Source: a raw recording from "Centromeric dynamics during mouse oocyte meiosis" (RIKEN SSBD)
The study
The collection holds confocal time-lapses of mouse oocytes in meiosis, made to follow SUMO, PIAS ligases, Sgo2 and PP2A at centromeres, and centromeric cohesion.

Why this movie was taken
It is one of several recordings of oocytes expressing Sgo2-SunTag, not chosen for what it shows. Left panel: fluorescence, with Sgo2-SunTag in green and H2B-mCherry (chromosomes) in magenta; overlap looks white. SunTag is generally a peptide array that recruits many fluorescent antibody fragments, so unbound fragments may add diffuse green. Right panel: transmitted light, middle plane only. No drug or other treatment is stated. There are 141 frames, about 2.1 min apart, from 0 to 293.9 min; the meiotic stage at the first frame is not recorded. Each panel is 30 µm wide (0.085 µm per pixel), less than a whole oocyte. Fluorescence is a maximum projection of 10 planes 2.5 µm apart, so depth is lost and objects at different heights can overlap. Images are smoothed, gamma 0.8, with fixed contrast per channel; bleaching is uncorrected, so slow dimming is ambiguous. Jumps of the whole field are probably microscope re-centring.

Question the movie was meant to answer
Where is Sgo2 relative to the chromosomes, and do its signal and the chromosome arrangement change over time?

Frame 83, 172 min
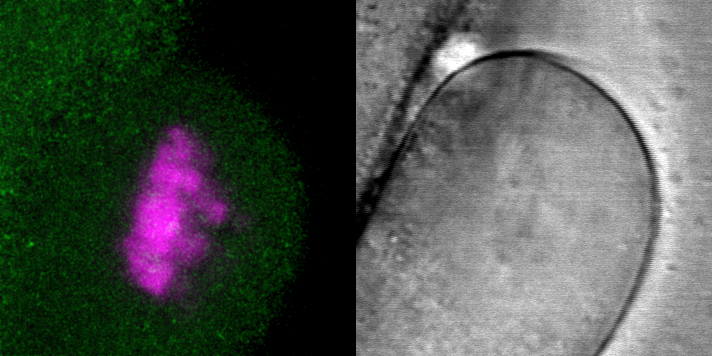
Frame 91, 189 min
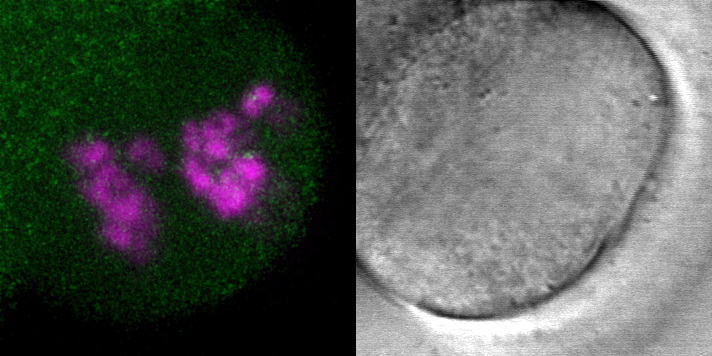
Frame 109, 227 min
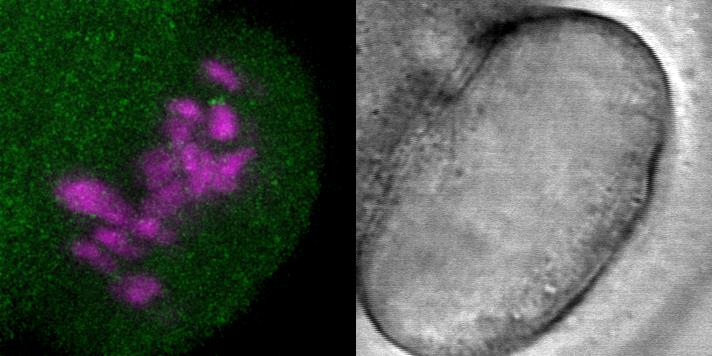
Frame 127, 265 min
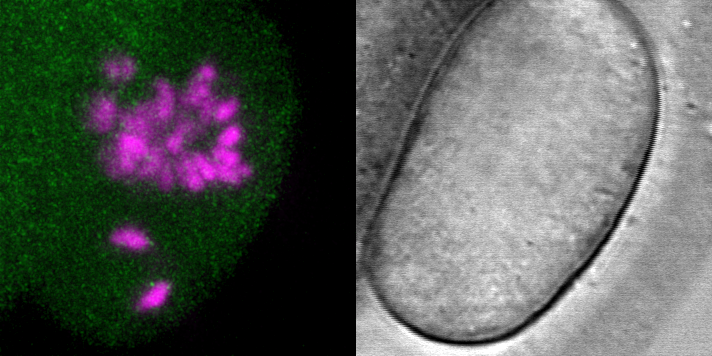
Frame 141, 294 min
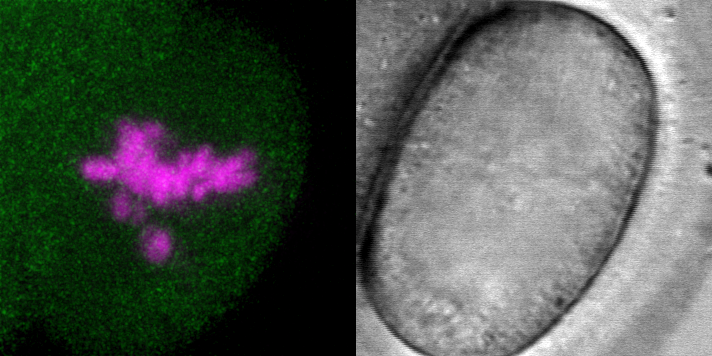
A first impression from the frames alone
Polar body chromosomes gather and scatter repeatedly, staying condensed without forming a nucleus or dividing. Seen: a compact band at 172–176 min, two groups at 185, rods at 202–218, a spread array at 227–252, a cluster at 260–269, another break-up at 277–286 and a band again at 294. Projection and tilt cannot easily explain rods reaching the outer cortex and returning. Inference: an active but unstable spindle, or short-lived capture by microtubules without stable bi-orientation, in cytoplasm that remains in M phase. Actin-driven stirring of unattached chromosomes is an alternative. The band appears again about 120 min after the first, so an oscillation is possible, but this is essentially one cycle.

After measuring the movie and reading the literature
One polar body's chromosomes keep rearranging for two hours
In one of the two mouse first polar bodies filmed, the condensed chromosomes spread, approached the cell's edge and regathered irregularly over about two hours with no nucleus or division seen, while in the other they kept a nearly fixed band; the cause was not tested.

The cause could not be tested: no tubulin or actin label, no drug, and no depth. The behaviour occurs in one of the two polar bodies filmed, and the second speaks against it being general.

In L9, after anaphase I at about 82-86 min, the set in the first polar body is compact and almost still for over an hour. A band at 172-176 min splits into two parallel groups by 185-189 min, rods separate, and the set is spread until about 258 min. It gathers near 273 min, loosens at 277-281 and ends as a ragged band. Projected radius of gyration runs 3.5, 6.1, 5.0, 6.6, 6.9, 4.2, 5.4, 4.1 µm. Gathering and scattering are confirmed; a regular oscillation is not.

Could projection have made it? Not alone. After best shift and rotation, frame-to-frame correlation is 0.79-0.85, against 0.97-0.99 in rigid controls. Allowing any affine distortion, to mimic tilt of a flat array, raises it only to 0.85-0.90, against 0.98-0.99; at five frames it is 0.74-0.77 against 0.95-0.99. Tilt and focus do contribute, and mergers could be overlap. Three bodies were followed out and back by eye, one to about 1.9 µm from the projected edge.

L18's polar body elongates a band and holds it nearly fixed for over 90 min. The oocyte-side sets in L13 and L17 scatter for hours, often as small rods with one Sgo2 dot. That is unexpected for normal metaphase II and keeps lost cohesion, an unstated treatment or a construct effect open for L9 too. Whether L9's bodies are dyads is unresolved: a 5.6% signal share and about 18 blobs suggest 20 dyads, but the counter is poorly calibrated and absolute intensity, with saturation and bleaching, points the other way.

An unstable spindle-like array is my best guess (about 45%); actin stirring (25%) and cohesion loss (20%) remain. The M-phase state is inferred from condensed rods and absence of a nucleus.

The record has no paper text; the likely source, Ding et al. 2018, was seen only as a citation. The nearest paper opened, PMC9858517, shows chromatids scattering and realigning in REC8-depleted mouse eggs. Ten searches found no description of this in a first polar body, so what is left as new is one example. Tubulin and actin labels in more polar bodies, with nocodazole or cytochalasin after spreading, would decide.

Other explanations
1. Actin or cytoplasmic stirring of unattached chromosomes, about 25%. For: varied directions, about 1 µm/min, polar body changes shape and shifts. Against: parallel two-group split. Not tested.

2. Loss of sister cohesion, by an unstated perturbation or the Sgo2-SunTag construct, so chromatids cannot bi-orient, about 20%. For: oocyte sets in L13 and L17, expected to align in metaphase II, also scatter, many as small rods with one Sgo2 dot; absolute intensity in L9 is low. Against: 5.6% share and about 18 blobs in L9. Dyad calibration failed to settle it.

3. Anaphase II at 185 min with later remixing, about 6%. Against: no clear rise in bodies, no cleavage; but the dyad test is inconclusive.

4. Projection, tilt and focus alone, about 4%. Against: affine-corrected correlation is still well below rigid controls. They probably do shape the bands, apparent mergers and dimming.

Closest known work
PMC9858517 (opened) is nearest. Same: chromosomes in mouse metaphase II cells scatter and often realign (about 62% of misaligned chromatids in controls), microtubules driving scatter and F-actin restraining it. Differs: eggs with REC8 removed, 3D tracking, single chromatids. Left as new: similar-looking motion in one first polar body, with dyad/chromatid state unresolved.

PMC12436617 (opened): separase control and cohesion after meiosis I; passages read do not describe polar body chromosome motion.

PMC8629431 (opened): live imaging of transferred dyads and chromatids; same limit.

PMC5430445 (opened): time-lapse of first polar body degeneration after activation; passages read do not describe its chromosomes rearranging.

PMC3179692 (opened): abstract says chromosomes induce spindle and actin caps in mouse eggs; first-polar-body terms had no match.

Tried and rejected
Regular oscillation: not supported. Rigid tumbling and tilt of a flat array: not sufficient. Dyad versus chromatid: two measures for dyads, one against, calibration poor; left open. Completed anaphase II: not supported, not excluded. L18 as a repeat: came out negative. Automatic edge distance is used only for the outer edge, because green merges with the oocyte on the other side. 3D tracking, microtubule or actin label and drug tests: cannot be run here.

